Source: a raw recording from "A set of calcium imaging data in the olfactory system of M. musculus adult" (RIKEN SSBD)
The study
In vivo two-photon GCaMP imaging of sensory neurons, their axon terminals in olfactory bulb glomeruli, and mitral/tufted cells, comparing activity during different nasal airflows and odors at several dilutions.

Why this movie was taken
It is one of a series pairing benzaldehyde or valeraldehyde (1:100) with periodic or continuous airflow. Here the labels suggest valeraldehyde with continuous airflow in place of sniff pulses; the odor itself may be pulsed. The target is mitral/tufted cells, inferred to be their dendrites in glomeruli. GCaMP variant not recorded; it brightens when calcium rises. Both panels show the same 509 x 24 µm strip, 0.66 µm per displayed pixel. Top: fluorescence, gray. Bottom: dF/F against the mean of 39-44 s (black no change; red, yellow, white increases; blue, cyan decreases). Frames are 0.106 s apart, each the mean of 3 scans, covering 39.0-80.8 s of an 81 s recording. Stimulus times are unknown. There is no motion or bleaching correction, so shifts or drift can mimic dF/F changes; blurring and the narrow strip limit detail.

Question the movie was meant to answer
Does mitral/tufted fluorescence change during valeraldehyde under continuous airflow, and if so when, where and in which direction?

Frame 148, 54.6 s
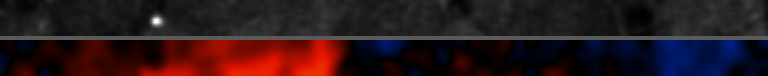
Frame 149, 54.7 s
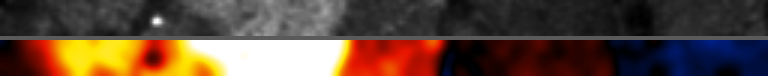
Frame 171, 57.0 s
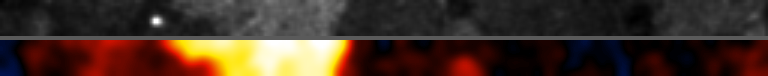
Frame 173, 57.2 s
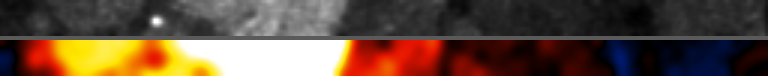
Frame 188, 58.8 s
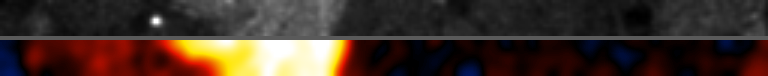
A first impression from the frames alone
One glomerulus-sized channel responds mainly at stimulus transitions. Seen: this channel responds mainly to the first odor volley, is nearly silent through the following volleys, rises again at about 61.5-62.2 s after the volleys end, and rises most persistently after the 72.7 s fall. The core follows every volley instead. Inference: these mitral/tufted cells may signal change (odor on, odor off, air off) through strong feedforward inhibition with rebound or disinhibition. The three events could also have different causes. The two later rises share a sign and region and both follow falling activity in another channel, which favours release from inhibition.

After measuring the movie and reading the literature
Channel's transition-only response is one trial's pattern
In one recording a patch of mouse smell-relay dendrites brightened mainly when the odor began, after it ended and when the air apparently stopped, but in the one repeat of the same condition the same patch followed every odor pulse, so these movies do not show a dedicated change detector.

The cause could not be tested: no sensory-terminal movies, flow records or varied odor durations come with these files, and there is one same-condition replicate. That replicate went against the change-detector reading.

The observation stands in movie 77. A glomerulus-sized channel peaks at +0.44 on the first volley, manages only +0.10 to +0.19 on the other nine, rises to about +0.24 near 62 s and to +0.67 at 74 s. The events share borders at the two dark gaps, and the 62 s hump is present in all five sub-regions. 'Nearly silent' overstates it: 7 of 9 later volleys exceed the baseline 99th percentile.

In 76, with the same caption and field, the channel follows all ten volleys at +0.50 to +0.86, although the core's volley amplitude hardly differs (0.195 against 0.186). In 78, with periodic airflow, 8 of 9 later volleys pass. The full three-event pattern appears in 0 of 5 other movies. A channel that follows every pulse in one trial and not the next is not a fixed change detector.

The events come apart. The hump follows the last volley by 1.7 s (77), about 2.4 s (76) and 4.7 and 5.4 s (72, 73), with none in the early window in 78. At the presumed air-off, the right channel falls 0.3-0.4 s before the channel rises in 3 of 3 valeraldehyde movies, which would fit release. Against it, in 72 and 73 the channel rises first, in 75 it falls, and the left channel rises as well in 76, 77 and 78.

Evidence that favours the first reader also exists: 72 and 73 repeat the large first response with weak following, the channel dips to about -0.1 before their late hump, and 76 has an early hump too. Onset weighting may therefore be real for benzaldehyde (2 of 2 continuous-airflow movies).

My reading, partly inference, is a channel with variable gain per volley and slow rises of uncertain, possibly different, origin (about 70%). Adaptation of input, inhibition and bursting remain open.

Each frame averages three scans with light smoothing, and motion is uncorrected; the bead moves up to 1.0 displayed pixel in 77. These could blunt small signals but not produce the difference between 76 and 77, which were treated alike.

The nearest opened paper, PMC13066794, already reports post-odor OFF activity in mitral/tufted glomerular dendrites, and PMC8059884 reports adapting inhalation responses that mirror glutamate input. What is left as new is the order of events at presumed air-off, in one field and one odor. The probable source paper could not be opened.

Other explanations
1. Change detector by feedforward inhibition with rebound or disinhibition, about 10%. For: first-volley dominance in 77, 72, 73; humps after odor in 76 and 77. Against: 76 and 78 follow volleys; the delay from last volley to hump is 1.7 s (77), about 2.4 s (76), 4.7 and 5.4 s (72, 73), with none in the early window in 78; 77's channel is not below baseline during volleys. In 72 and 73 it does fall to about -0.1 after odor before the hump, which is compatible with inhibition but also with lower input.
2. Pattern inherited from sensory input (adaptation or reduced glutamate), one mechanism inside the best explanation, roughly half of it. For: PMC8059884. Not testable here.
3. Air-off rise as release from inhibition by an airflow-dependent neighbour, about 35% for valeraldehyde. For: in 76, 77 and 78 the right channel falls first, by 0.32, 0.42 and 0.32 s at half of each excursion. Against: in 72 and 73 the channel rises 0.3 and 0.2 s before the half fall; in 75 it falls; the left channel rises too in 76, 77 and 78, so it is not specific; at the 20% threshold 78's lead is only 0.11 s because its signal is cycle-modulated. Order is not cause.
4. Spontaneous or burst-like activity, about 15%. For: 75 bursts from about 67.3 s with no matching change in other channels, and rises again near 80 s. Against: no comparable event in 39-54 s in any of six movies.
5. Motion, bleed-through or display, about 3%. Against: a check. The 77 volley residue (0.006 absolute) peaks one frame before the core, so it is not simply core light.

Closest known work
Nearest: PMC13066794 (opened, passages): two-photon imaging of mitral/tufted glomerular dendrites; distinct, anticorrelated ON and OFF responses lasting after odor. Same: M/T dendrites rising after odor. Differs: trial-averaged population, no airflow-off in the passages read; here one channel also responds at onset. What is left as new is only the order at presumed air-off in 3 of 3 valeraldehyde movies, same field.
PMC8059884 (opened, passages): M/T glutamate and calcium over successive inhalations facilitate, adapt or are suppressed; input and output highly correlated, little evidence for feedforward inhibition. Same: onset-weighted responses. Differs: no offset or air-off test in the passages read.
PMC3578271 (opened, passages): OFF juxtaglomerular cells verified with three odor durations; 2% of responding glomerular regions OFF. Differs: cell type.
PMC13116878 (opened, passages): basal glomerular activity depends partly on nasal airflow. Differs: no rise at air-off in the passages read.
PMC8127944 (opened, passages): plume tracking, with onset and offset excluded from its correlation.
PMC6597857, PMC3027679, PMC4585128: search only, not opened.

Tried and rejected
Literal silence during later volleys: rejected. Motion or focus as the cause of the large events: unlikely (gap-bounded profiles, sub-regions agree), though there is no motion correction and the bead moves up to 1.0 pixel in 77 and 1.6 in 76. Core light: rejected as the cause of the 76-77 difference. Steady rundown over trials: unlikely if file numbers are recording order, because 78 follows strongly, but its airflow differs. The automatic 76 hump search in a check returned the tail of the last volley; the printed trace dips to 0.00 at 62.1 s and reaches +0.19 at 63.2 s, and a check (window 61.4-64.4 s) gives 0.155-0.169 in all five sub-regions. In 75 and 78 the baseline is cycle-modulated; 75's volley-locked 0.066 is below its null of 0.140.
Processing: each frame averages 3 scans and the panel is lightly smoothed, which can blunt sharp volleys, but 76, 77 and their baselines were treated alike, so it cannot create the 76-77 difference. The excerpt starts at 39 s, so earlier spontaneous events are unseen. Fixed contrast and undetermined detector offset affect dF/F size, not event order.

